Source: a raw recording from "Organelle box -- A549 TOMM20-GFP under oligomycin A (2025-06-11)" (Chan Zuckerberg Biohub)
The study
Live, uninfected A549 human lung adenocarcinoma cells, endogenously GFP-tagged at TOMM20 (mitochondrial outer membrane), were given oligomycin A (0.5 or 5 uM), which blocks mitochondrial ATP synthase, or the vehicle DMSO, 3 h or 21 h before the first frame, and imaged on a spinning-disk confocal.

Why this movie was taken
It is one of nine fields of well 05 (0.5 uM oligomycin A, given 3 h before the first frame), in a set covering six conditions, one well each; it was not chosen for what it shows. Fields may overlap and are not independent replicates. Top left: TOMM20-GFP. Top right: brightfield, one plane. Bottom left: nuclear stain. Bottom right: GFP in green merged with nuclear stain in magenta. There are only three frames, at 3, 4 and 5 h after treatment; cells can move, divide or detach unseen between them. Scale 0.349 µm per pixel. GFP is a maximum projection that may not span the cells' whole depth. Fluorescence is shown at gamma 0.7 with fixed contrast, and the brightest parts can saturate. Bleaching, drift and focus are uncorrected.

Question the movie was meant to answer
What, if anything, happens to the mitochondrial marker, nuclei and cell shape between 3 and 5 h after 0.5 uM oligomycin A, and how does this compare with DMSO?

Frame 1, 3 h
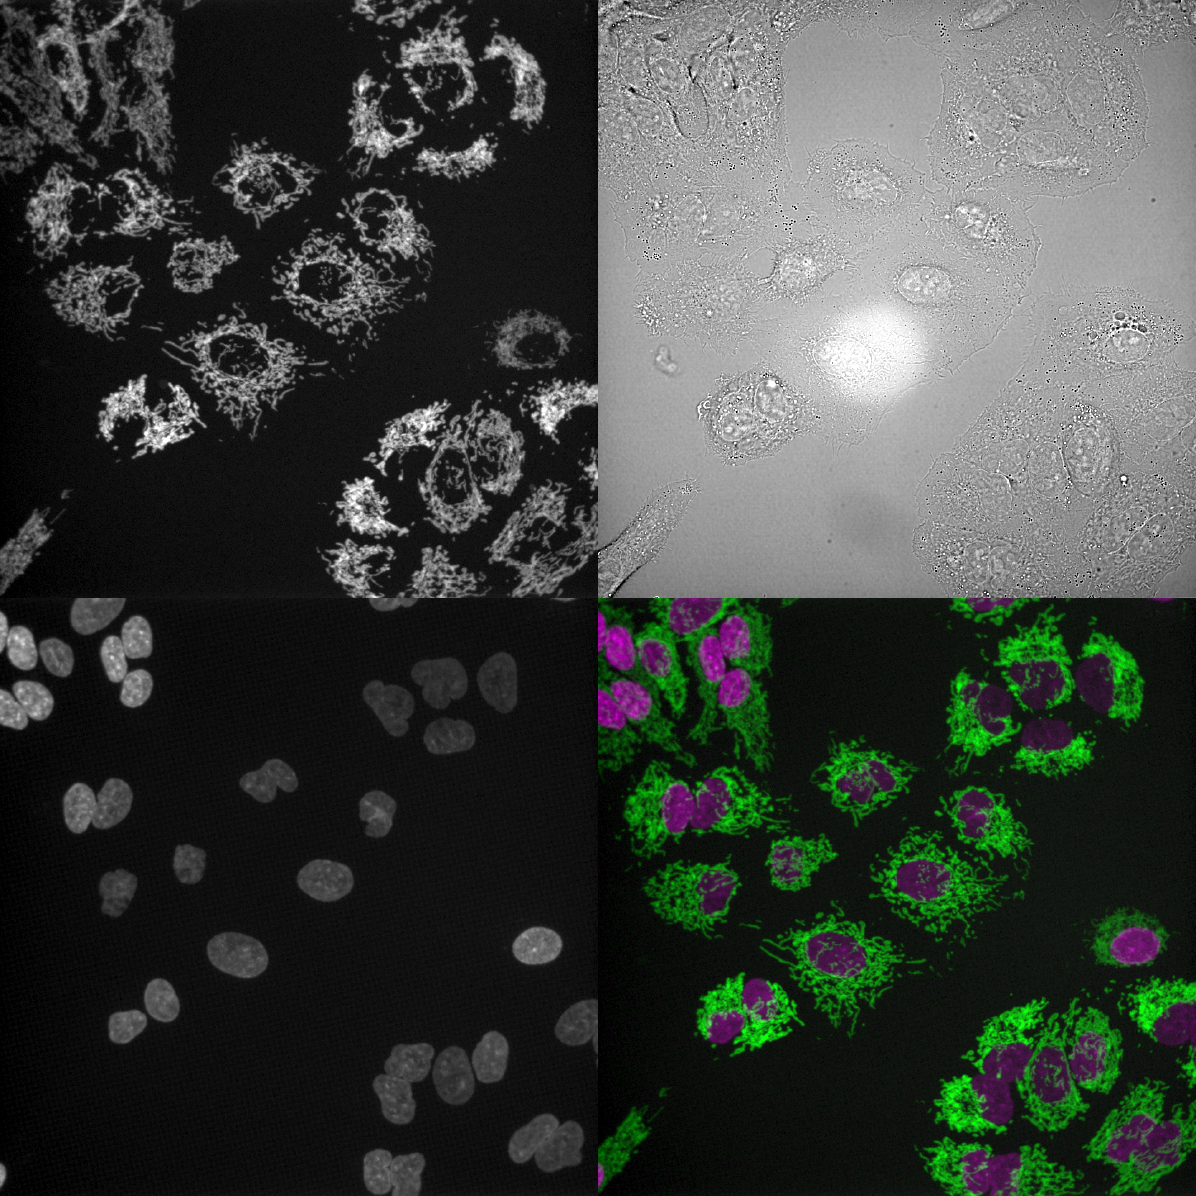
These A549 cells carry GFP on TOMM20, a receptor subunit of the protein-import complex in the mitochondrial outer membrane, so the signal shows where mitochondria lie and how they are shaped, not their membrane potential or ATP output. Normally, respiration pumps protons across the inner membrane and ATP synthase uses their return to make ATP, while fusion and fission continually remodel the network. Oligomycin A blocks that proton return, which typically slows respiration and raises membrane potential. Glycolysis can often cover the ATP shortfall in such tumour cells, but in neuroblastoma cells a higher dose promoted OPA1 cleavage and fragmentation (PMC7914502).

Three hours into treatment, the cells still keep extended mitochondria: threads and short rods crowd around the nuclei, and some reach outward into the thin, spread cytoplasm seen in brightfield. Wholesale fragmentation has not occurred. Nuclei look interphase, without obvious condensed or mitotic chromatin, though several are lobed or closely paired. The cells vary: a crowded cluster has brighter nuclear stain and dimmer TOMM20, and one separate cell combines weak TOMM20 with vacuoles beside its nucleus. Two DMSO fields at 3 h show the same threads and rods, and one also has a bright-nucleus, dim-TOMM20 cluster and vacuolated cells, so none of these features marks oligomycin.

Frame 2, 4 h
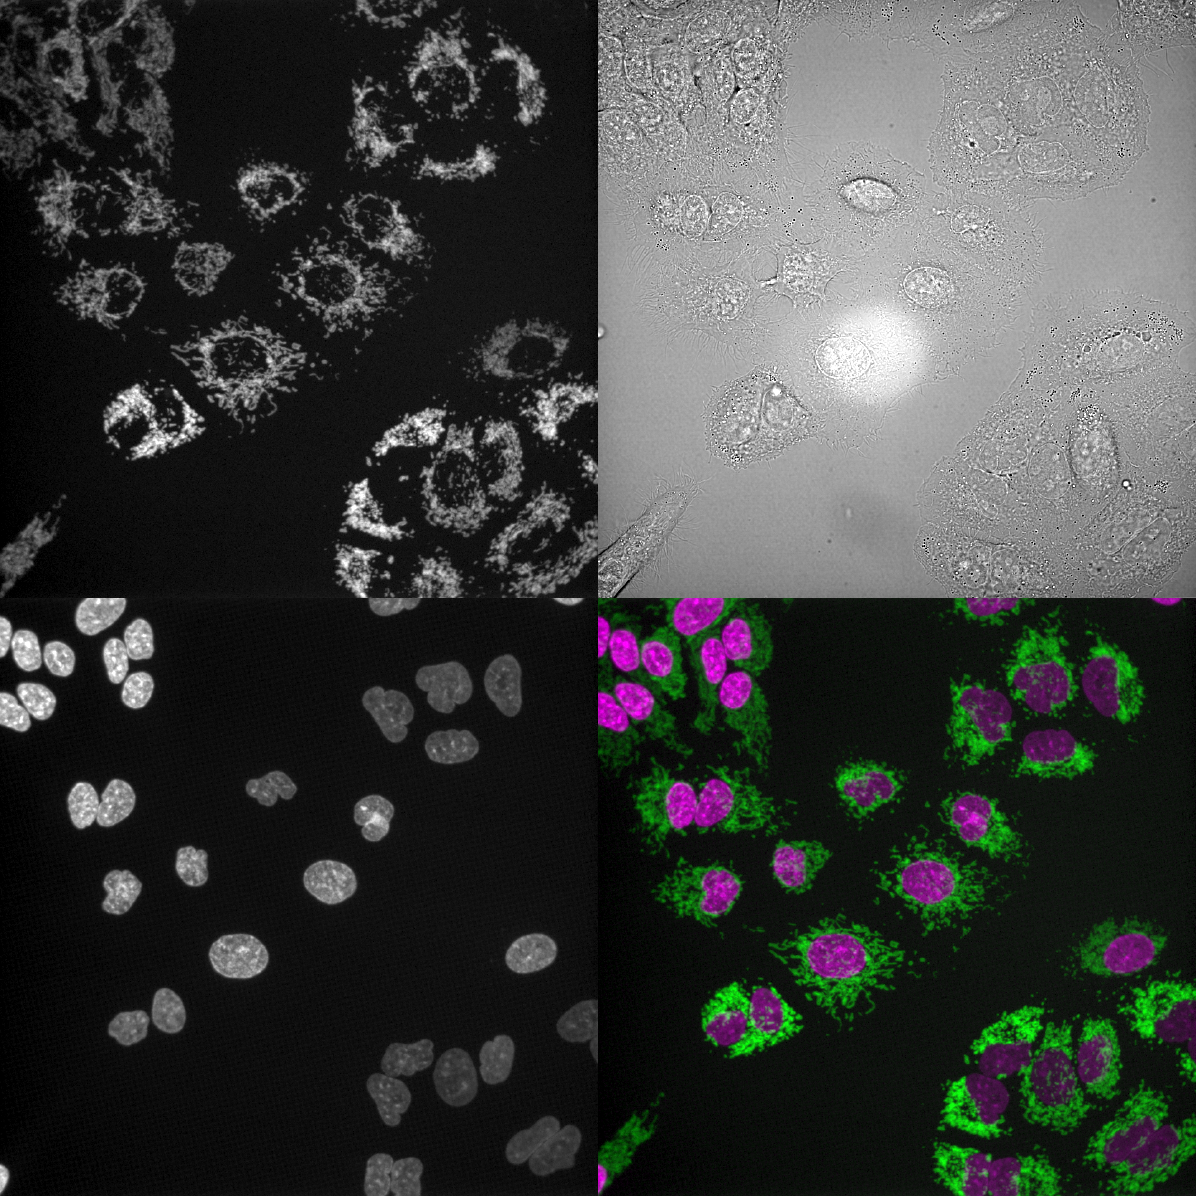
Many A549 cells have shifted their mitochondria toward shorter pieces: threads resolved at 3 h are now mostly short rods and dots, clearest in the crowded lower-right group, while a large central cell keeps some longer tubules. Fission has probably outpaced fusion, but ATP synthase block need not be the trigger: in two DMSO fields isolated mitochondria shorten as much over this hour (mean about 3.1 to 2.5 µm, against 2.8 to 2.4 µm here). Light or culture stress shared by all wells fits better; any AMPK or OPA1 involvement is unseen. TOMM20 also dims by about a fifth, within the range of the DMSO fields, as bleaching would produce without loss of mitochondria.

Some cells reshape: one near the centre gathers its mitochondria tightly around its nucleus, and a neighbour's edge becomes spiky, suggesting partial retraction. The separate cell keeps a few vacuoles beside its nucleus, rearranged and fewer in this plane.

Nuclear stain rises about 1.8-fold in the typical nucleus while nuclei largely keep their area, so continued dye uptake is likelier than apoptotic condensation. The rise is patchy: the lower-right group and the separate cell hardly change. DMSO nuclei stay nearly flat over this hour, so the early rise could be drug-related, but one well per condition and sparser cells here leave that open.

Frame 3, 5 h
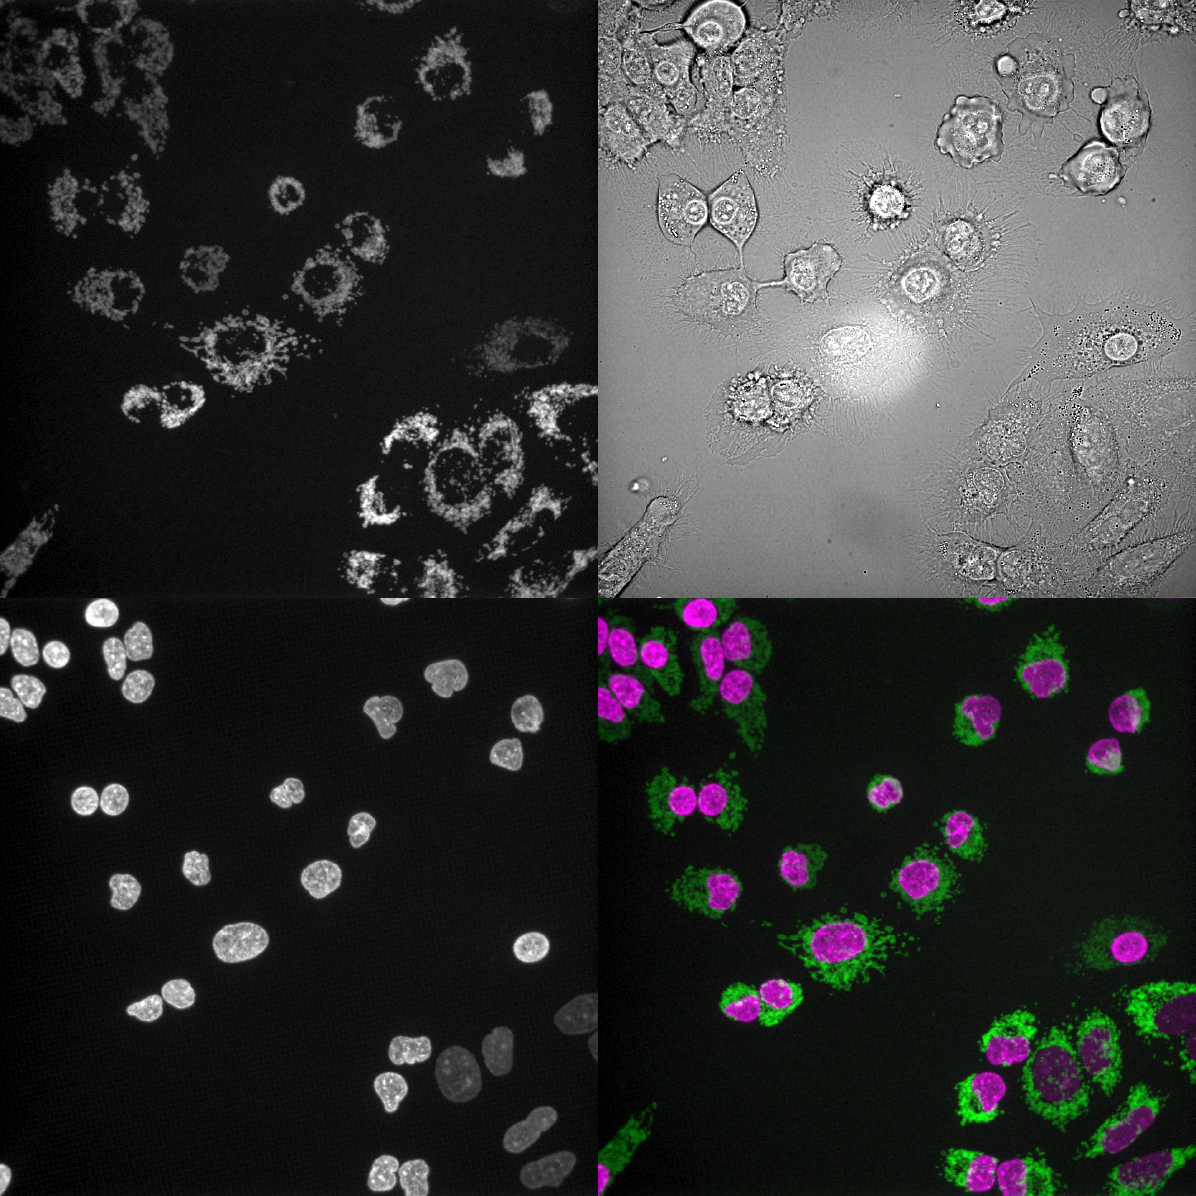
The A549 cells are now losing attachment and shape: many have pulled in their thin cytoplasm, leaving radiating retraction fibres or tethers to neighbours, and several, notably the upper-right group, carry smooth blebs. Failing energy supply and ion balance could weaken adhesion and the membrane's hold on the actin cortex, but DMSO cells also begin retracting and leaving fibres over this hour, so a stress common to the wells, perhaps light, must contribute.

In retracting cells the mitochondria round into dots and small rings and collapse around nuclei, suggesting fragmentation and perhaps swelling. The large central cell still keeps short tubules, and parts of the lower-right group stay spread. TOMM20 dims again, by an amount similar to one of two DMSO fields; bleaching remains possible.

Many nuclei shrink, round up and stain brighter: the typical nucleus loses about a third of its area in this hour, against 8 to 14% in the DMSO fields. Dye uptake alone, favoured at 4 h, no longer suffices. Losing the tension that flattens them, or chromatin compaction, probably contributes. None visibly fragments, so apoptosis is unproven. The stronger shrinkage suggests that oligomycin worsens a collapse that vehicle cells also start, though single wells and differing cell density prevent a firm conclusion.

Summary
TOMM20-GFP marks the mitochondrial outer membrane, so it shows mitochondrial shape and position rather than function. Oligomycin A blocks ATP synthase. In other cells this can raise membrane potential and push remodelling toward fission (PMC7914502), while glycolysis may cover much of the ATP shortfall. At 3 h these A549 cells were mostly spread, with threads and short rods around large interphase nuclei. By 4 h many mitochondria were short rods and dots, a few cells were drawing in, and nuclear stain had brightened in many nuclei that largely kept their size. By 5 h many cells had retracted, leaving fibres and tethers, and several blebbed. Their mitochondria became dots and rings packed around nuclei that were smaller and brighter. The response was uneven: the large central cell and part of the lower-right group retained more of their mitochondrial spread and nuclear size. Mitochondrial shortening preceded most of the retraction, but three hourly frames cannot show that it caused it, and vehicle cells shortened too.

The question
Largely answered for these fields, but not as proof of a drug effect. Between 3 and 5 h in 0.5 µM oligomycin A, mitochondria shorten and gather around nuclei, TOMM20 falls by about 45%, nuclear stain rises, and cells retract. Two DMSO fields also show shortening from 3 to 4 h, TOMM20 falls of roughly 30 and 50%, late dye brightening and some retraction, so these are not specific to oligomycin; bleaching could explain the dimming. What differs is degree and timing. About 71% of tracked nuclei here lost more than a quarter of their area by 5 h, and 75 to 91% in two other fields of this well, against 10 and 35% in DMSO and 94% in one 5 µM field. Stain rose by more than 30% by 4 h in 71% of nuclei here and just under 40% in the sister fields, against 2 and 16% in DMSO. Stronger nuclear shrinkage with oligomycin is therefore suggested, moderately, on top of a stress shared by all wells. One well per condition, and denser cells in the DMSO fields, prevent a firm attribution. No nuclear fragmentation is visible here, so apoptosis is unproven.

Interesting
Nuclear shrinkage can occur without full retraction. By 5 h the separate right-hand cell has lost over 40% of its nuclear area and has a small, round nucleus, but remains broadly spread. Nuclear volume loss or chromatin compaction may therefore contribute beyond lost flattening; moderately confident. Three-dimensional nuclear volumes with an actin label would test this.

Neighbours diverge. In the lower-right group, nuclei that stay dim largely keep their size at 5 h, while adjacent ones brighten about threefold or more and many shrink by about a third. Dye-sensitised light damage is possible, and late retraction in DMSO fits it, but the crowded upper-left cells, bright from the start, mostly stay attached. The pattern is clear, its cause uncertain. Varying dye and light dose, with and without drug, would help.

Stain often rises before nuclei shrink, between 3 and 4 h, an hour when DMSO nuclei stay nearly flat. If the dye is a pump substrate such as Hoechst, low ATP could weaken efflux: blocking glycolysis abolished Hoechst exclusion in myeloma side-population cells (PMC3206937). Yet only about 6% of A549 cells formed a dye-excluding, ABCG2-rich fraction (PMC6000669), so lost ABCG2 efflux alone fits poorly with a rise in most nuclei; other pumps or greater membrane leakiness are alternatives. This is speculative. Pump inhibitors, an ATP sensor and dye-uptake curves with and without drug would distinguish them.

